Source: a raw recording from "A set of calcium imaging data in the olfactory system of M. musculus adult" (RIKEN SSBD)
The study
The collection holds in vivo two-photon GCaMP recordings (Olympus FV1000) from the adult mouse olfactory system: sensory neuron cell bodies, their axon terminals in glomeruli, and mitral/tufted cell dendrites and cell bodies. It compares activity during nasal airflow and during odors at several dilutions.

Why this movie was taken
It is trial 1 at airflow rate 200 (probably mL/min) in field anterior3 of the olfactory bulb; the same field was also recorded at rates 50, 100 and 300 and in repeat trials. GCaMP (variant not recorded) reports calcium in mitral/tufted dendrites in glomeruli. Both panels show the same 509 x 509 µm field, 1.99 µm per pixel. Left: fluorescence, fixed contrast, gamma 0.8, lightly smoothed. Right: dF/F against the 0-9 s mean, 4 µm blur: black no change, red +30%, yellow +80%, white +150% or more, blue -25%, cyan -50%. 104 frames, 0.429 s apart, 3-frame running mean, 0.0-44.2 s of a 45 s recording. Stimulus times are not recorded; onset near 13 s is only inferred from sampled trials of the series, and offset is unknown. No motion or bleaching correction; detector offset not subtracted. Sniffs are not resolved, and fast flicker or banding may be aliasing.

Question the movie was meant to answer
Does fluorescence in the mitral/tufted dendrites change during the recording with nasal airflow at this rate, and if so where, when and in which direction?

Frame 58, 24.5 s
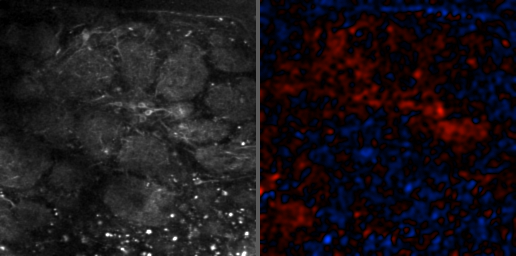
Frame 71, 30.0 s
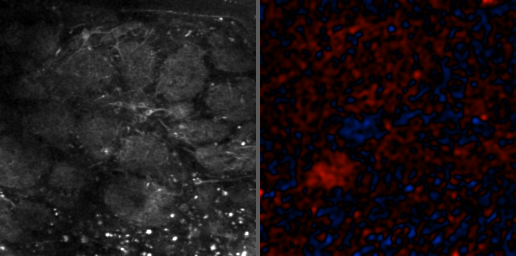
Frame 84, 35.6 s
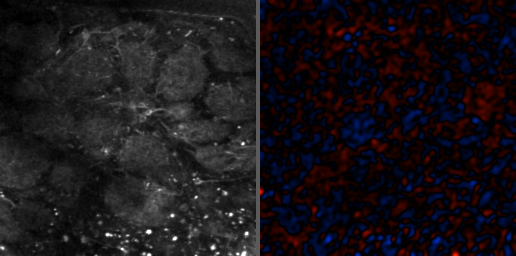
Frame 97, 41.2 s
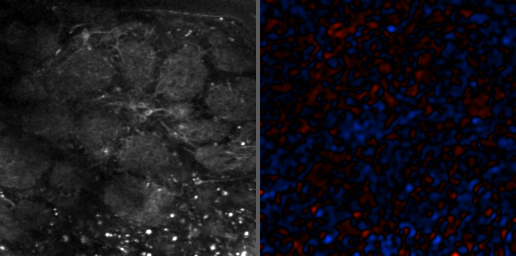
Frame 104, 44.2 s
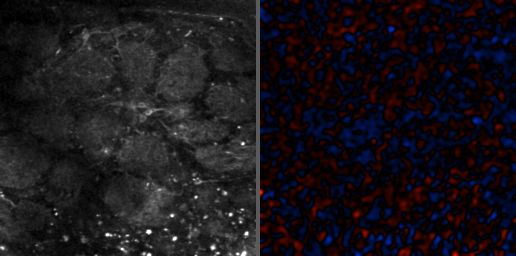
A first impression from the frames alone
Undershoot in one strong responder, absent in even stronger neighbours. A coherent dip fills this glomerulus from 24.5-24.9 s and is visible in most later frames. The elongated and small glomeruli, which responded more and for longer, show no comparable whole-glomerulus dip, so undershoot does not scale with response size. This glomerulus also showed coherent weak rises before onset (9.9 s, 12.4-12.9 s), so it may have unusual tonic or bursting activity that airflow switches off, leaving fluorescence closer to its true floor. That is an inference. A local inhibitory motif or loss of tonic input fits better than bleaching, since the dip waxes and wanes.

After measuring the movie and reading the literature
One smell-relay glomerulus dims after airflow excitation ends
In five of five stronger-airflow recordings of one field in one mouse, the same olfactory bulb glomerulus fell about 6-11% below its starting brightness after being excited and stayed low for about 20 seconds, while the four or five neighbours that responded more strongly in each recording never fell as far.

What cannot be tested comes first. Stimulus times, breathing, depth and sensory-terminal signals are missing, so the cause of this dip is open, and everything comes from one field in one animal.

Nasal airflow excites most glomeruli here, and most then settle near their resting brightness. The round glomerulus left of the ring-shaped cell bodies does not. It rises by 263%, crosses baseline at 24.5 s and stays below it, averaging -8.9% over the next five seconds and -6.6% over the last eight. In five of five movies at rates 200 and 300 it falls 6.0-11.1% and is the deepest of sixteen glomeruli. No random disc of the same size falls as far, among more than 1,750 in each movie.

The first reader was right that response size does not set the dip: in 24 cases a neighbour responded more strongly, and in none did it dip as far. Weak scaling remains possible. The glomerulus is not alone, however. One at the upper right falls 4.6-7.8% in the same five movies.

Processing is unlikely to have made it. The running mean spans about 1.3 s and the dip about 20 s. Changing the baseline, ROI or assumed detector offset alters its size and not its sign. Registration leaves it unchanged. Recovery by the next numbered trial argues against bleaching. The movie is one optical plane, not a projection, so axial movement and local blood-volume change stay open; within the glomerulus the dip follows resting brightness, as absorption would predict.

The rate-50 movie does not count as a clear repeat. Its dip is -8.0%, but surrounding neuropil falls 6.1%, two other glomeruli fall by over 6%, and brightness was already declining before onset; against the last pre-onset seconds the dip is only 4.4%. I therefore draw no conclusion about whether the dip needs airflow to stop.

The best reading is reduced resting activity after strong excitation. In the five movies brightness falls 3-9% below its lowest pre-stimulus frame. Fluctuations also shrink in both dipping glomeruli, but in some others as well, and in the main movie the target's own fluctuation grew. The claim of unusual bursting beforehand fails: its fluctuations are mid-range. Sensory adaptation, intrinsic adaptation and inhibition are not separated.

Suppression after excitation is known: mitral/tufted glomeruli excited by odors can be suppressed long after odor offset (PMC13066794), and suppression often reflects lost glutamate drive (PMC8059884). What remains new is narrow: a reproducible undershoot after airflow, in two of sixteen glomeruli, not matched by stronger responders. The probable source paper could not be read.

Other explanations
1. Bleaching, in-plane motion, detector offset, display processing (0.05). Against: recovery between trials, unchanged by registration, inter-trial displacement up to 2.4 px with F0 change <=3.3% at 200/300, no dip in stronger or dimmer ROIs. For: a dark top strip also falls 0.003-0.004 in the 200/300 movies, against T's 0.008-0.015.
2. Axial shift (0.05): not measurable in one plane; a local shift is unlikely as neighbours do not dip, but not excluded.
3. Generic indicator or calcium-extrusion undershoot scaling with load (0.05). Against: 0 of 24 stronger cases match T. A glomerulus-specific extrusion difference is not excluded.
4. Lateral inhibition from the dim-left neighbour (0.1). For: it rises 12-17% while T is low in the 200/300 movies, with correlation -0.16 to -0.56 after 25.5 s. Against: at rate 50 the correlation is +0.75 and the neighbour is at +1.8% in the 19-24 s window, but that T dip is itself equivocal. Unseen glomeruli could inhibit.
5. Local haemodynamic absorption (0.15). Against: strongest responders lack it; no vessel shape. For: within T the dip tracks F0 (r -0.58 to -0.78) as absorption would, although also evoked amplitude (-0.46 to -0.81; 200/300). Dark strips at lower left also fall (map).
6. Raised starting baseline (0.1). For: T starts at +5-6% at 0 s in several trials. Against: the dip survives baselines beginning at 2 or 9 s.

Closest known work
PMC13066794 (passages read), nearest: Thy1-GCaMP6f mitral/tufted glomeruli after 5-s odors; OFF patterns anticorrelated with ON, partly through suppression of ON responders, lasting seconds to the inter-trial interval. Same: glomerular dendritic calcium, long suppression after excitation. Differs: odors and population correlation. Left as new: airflow as stimulus, and two named glomeruli dipping reproducibly while stronger responders do not.
PMC8059884 (passages read): suppressive MT calcium usually accompanies glutamate below baseline. Differs: during odor.
PMC13116878 (passages read): stable glomerulus-specific basal activity, partly airflow-driven. Differs: no post-airflow undershoot in passages read.
PMC11908152 (passages read): odor suppression in subsets of MT glomeruli. PMC4801895 (passages read): heterogeneous lateral inhibition, but <50 ms. PMC4585128 (passages read): evoked responses reduced for minutes after 30-s odor; resting undershoot not addressed in passages read. PMC3610170 (passages read): offset effects can follow sniff bursts, unmeasured here. PMC5719977 (opened): search terms gave no match. PMC8127944 (opened): nothing on undershoot in passages read. PMC4463813, PMC8982644 (mitral AHP): abstracts only, not opened.

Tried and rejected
Bleaching and in-plane motion: rejected. Scaling with evoked size: none detected, weak scaling not excluded. Unusual pre-onset burstiness: not supported. Loss of fluctuation specific to dippers: not shown. Antagonism with dim-left: opposite sign at rate 50. Uniqueness of T: rejected, TR dips too. My earlier reading that rate 50 shows a post-excitatory dip during continuing flow: withdrawn as evidence, since baseline drift and shared neuropil dip explain most of it. The 100-rate movie and second 300 trial were not opened (movie limit).

